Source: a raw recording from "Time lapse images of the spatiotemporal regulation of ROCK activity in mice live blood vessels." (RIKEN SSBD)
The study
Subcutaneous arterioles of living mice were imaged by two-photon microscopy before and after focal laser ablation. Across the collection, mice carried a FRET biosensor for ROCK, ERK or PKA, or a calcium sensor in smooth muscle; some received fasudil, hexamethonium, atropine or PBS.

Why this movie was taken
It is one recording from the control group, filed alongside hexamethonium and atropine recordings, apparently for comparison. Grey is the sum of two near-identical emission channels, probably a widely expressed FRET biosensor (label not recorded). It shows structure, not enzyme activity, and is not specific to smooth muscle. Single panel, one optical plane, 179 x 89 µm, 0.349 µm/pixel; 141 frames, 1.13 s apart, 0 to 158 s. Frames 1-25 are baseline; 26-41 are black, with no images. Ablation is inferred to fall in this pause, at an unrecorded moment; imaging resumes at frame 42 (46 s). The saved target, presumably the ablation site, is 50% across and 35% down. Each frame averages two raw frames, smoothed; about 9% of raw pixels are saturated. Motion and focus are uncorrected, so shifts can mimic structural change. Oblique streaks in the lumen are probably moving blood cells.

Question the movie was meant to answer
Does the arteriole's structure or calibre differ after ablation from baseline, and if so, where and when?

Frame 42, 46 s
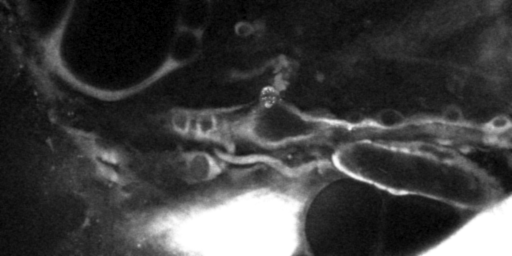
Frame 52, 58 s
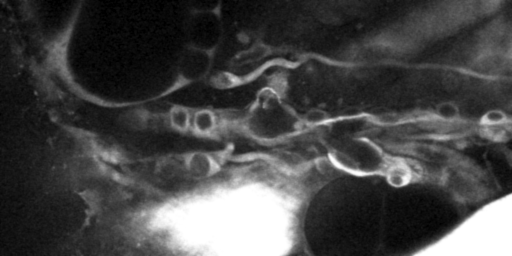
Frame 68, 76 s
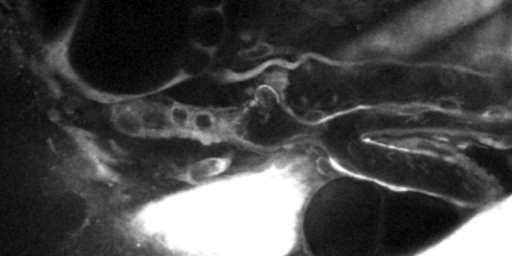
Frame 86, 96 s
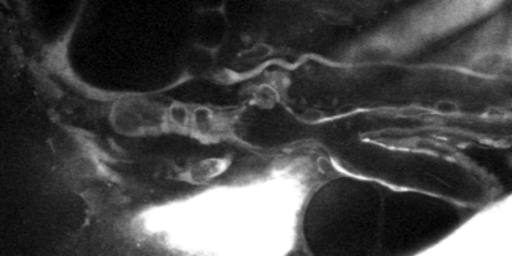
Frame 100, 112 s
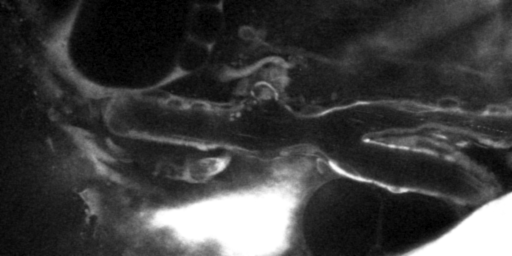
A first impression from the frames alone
Blood-cell streaks cross an apparently dead-end pocket before the trunk reopens. Seen: streaks lie in the pocket at 72, 81, 90 and 99 s, while the trunk path upstream still looks filled by rounded nucleated cells (it first parts at about 102 s). Several slope the same way as the baseline streaks. Known: sustained flow needs both an inlet and an outlet. Inference: the occlusion may leak outside this plane, a hidden side branch may feed the pocket, cells may recirculate from the fork, or blood may enter from the fork and leave through the wound. A same-direction slope would favour residual forward flow, so the in-plane closure may overstate haemostasis. I have not measured direction.

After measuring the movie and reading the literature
Blood moves through an arteriole that looks blocked
In one mouse arteriole, about 30 seconds before a blocked-looking stretch opened in the picture, blood cells already streaked through the pocket next to it in the direction seen before laser injury, possibly fed by a channel outside the single imaged plane.

The decisive test, seeing where blood enters, cannot be run: there is no z-stack and no labelled plasma. The nearest substitute, streaks in the closed-looking trunk, came out empty (3 of 28 frames above the fat-cell range, 2 below). The hidden channel is therefore an inference.

What is seen is simpler. After laser injury a small dark pocket beside the wound holds no streaks visible by eye until about frame 64. From frame 64 to 91, 16 of 28 frames score above the fat-cell range with the baseline slope sign, 11 are neutral and 1 is opposite; three other settings give 17-19 above and 2 below. The named frames 65, 73, 81 and 89 all score high. The score is imperfect: 4 of 13 earlier frames also exceed the range, a second fat box drifts, and the score follows focus.

If the scan direction was unchanged, the cells move as they did before injury. Two frames, 67 and 80, show single tracks through the waist into the lower branch, whose score rises and falls with the pocket's (rho 0.51). At the fork itself slopes are mixed, 17 above and 6 below. Angles flatten from frame 64 to 91 (rho -0.74, 10 frames), suggesting acceleration. Neutral frames may mean stopped flow or simply few visible cells; the test for that failed.

So the pocket is not a dead end downstream. Upstream, the 'nucleated cells' stay in place and lie in the upper wall when the trunk opens. Trunk brightness follows focus jitter, though not significantly on the right before opening, and two frames after reopening look filled again. A narrowed lumen outside the plane fits best, at about 60%. A hidden side branch remains possible. Real narrowing was also present, since jitter never exposed an open right-hand trunk before about frame 91.

Data handling matters. There is no projection. A single plane could by itself create the closed look. Averaging two raw frames can double or mix streaks and blur slow cells, but should not favour one slope in lumen over fat.

None of five other movies clearly repeats it; one resembles it weakly, and one shows a sealed pocket with slow round cells.

The nearest paper opened models flow around laser-injury clots in mouse arterioles (PMC10771506). What is left is timing in one vessel. Escape of blood was not measured, so nothing is shown about haemostasis. The source paper was not found.

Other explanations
1. Hidden side branch feeding the pocket, about 18%. For: gives forward flow with the trunk shut, and no streaks were scored in the trunk. Against: none seen in baseline; not excluded out of plane.
2. Oscillating or recirculating flow from the fork, about 12%. For: bouts; 6 of 28 waist/fork frames with opposite slope; some up-right streaks in the upper fork at f79 and f83. Against: only 1 of 28 pocket and 0 of 28 lower-branch frames opposite.
3. Entry from the fork and exit through the wound, about 5%. For: debris and a growing mass at the target. Against: needs the opposite slope in the pocket.
4. Scan noise, averaging, focus or tissue motion, about 5%. For: score follows focus phase (rho 0.41); upper fat control drifts. Against: lower fat 0 of 28 above, 1 below; streaks bend along the lumen.
5. Passive emptying of the pocket: minor. The pocket mask grows (1051 px at f64, 1695 at f91) while cells keep crossing.

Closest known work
PMC10771506 (opened at passages) is nearest: laser perforation of mouse cremaster arterioles, with intravital imaging and flow modelling around the clot; inflow came from platelet tracking before injury (1300 um/s). Same: laser-injured mouse arteriole, flow past the injury. Differs: modelled flow around a clot, not cells seen crossing a pocket beside a closed-looking trunk.
PMC6610068 (opened at passages): streak angle gives red-cell velocity, biased by scan direction and speed. Differs: line scans, brain vessels without injury.
PMC6971292 (search opening only): precapillary sphincters gate inflow; physiological, brain.
Left as new: the timing in one vessel, streaks about 30 s before the trunk opens in plane. Eight literature searches did not show that event.

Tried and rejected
Maximum line response: dominated by growing edges and wound debris. Lag-1 texture correlation to tell static from moving cells: failed its control (flowing baseline 0.84), so stasis in the gaps is not shown. Lower-tissue brightness as focus proxy and darkest-row trunk measure: saturation and tissue below the vessel. Upper fat box as null: drifts. Absolute velocity and direction: scan rate, scan direction and raw frames unavailable. Earlier 'half baseline, then twice baseline' speeds dropped: too few frames.

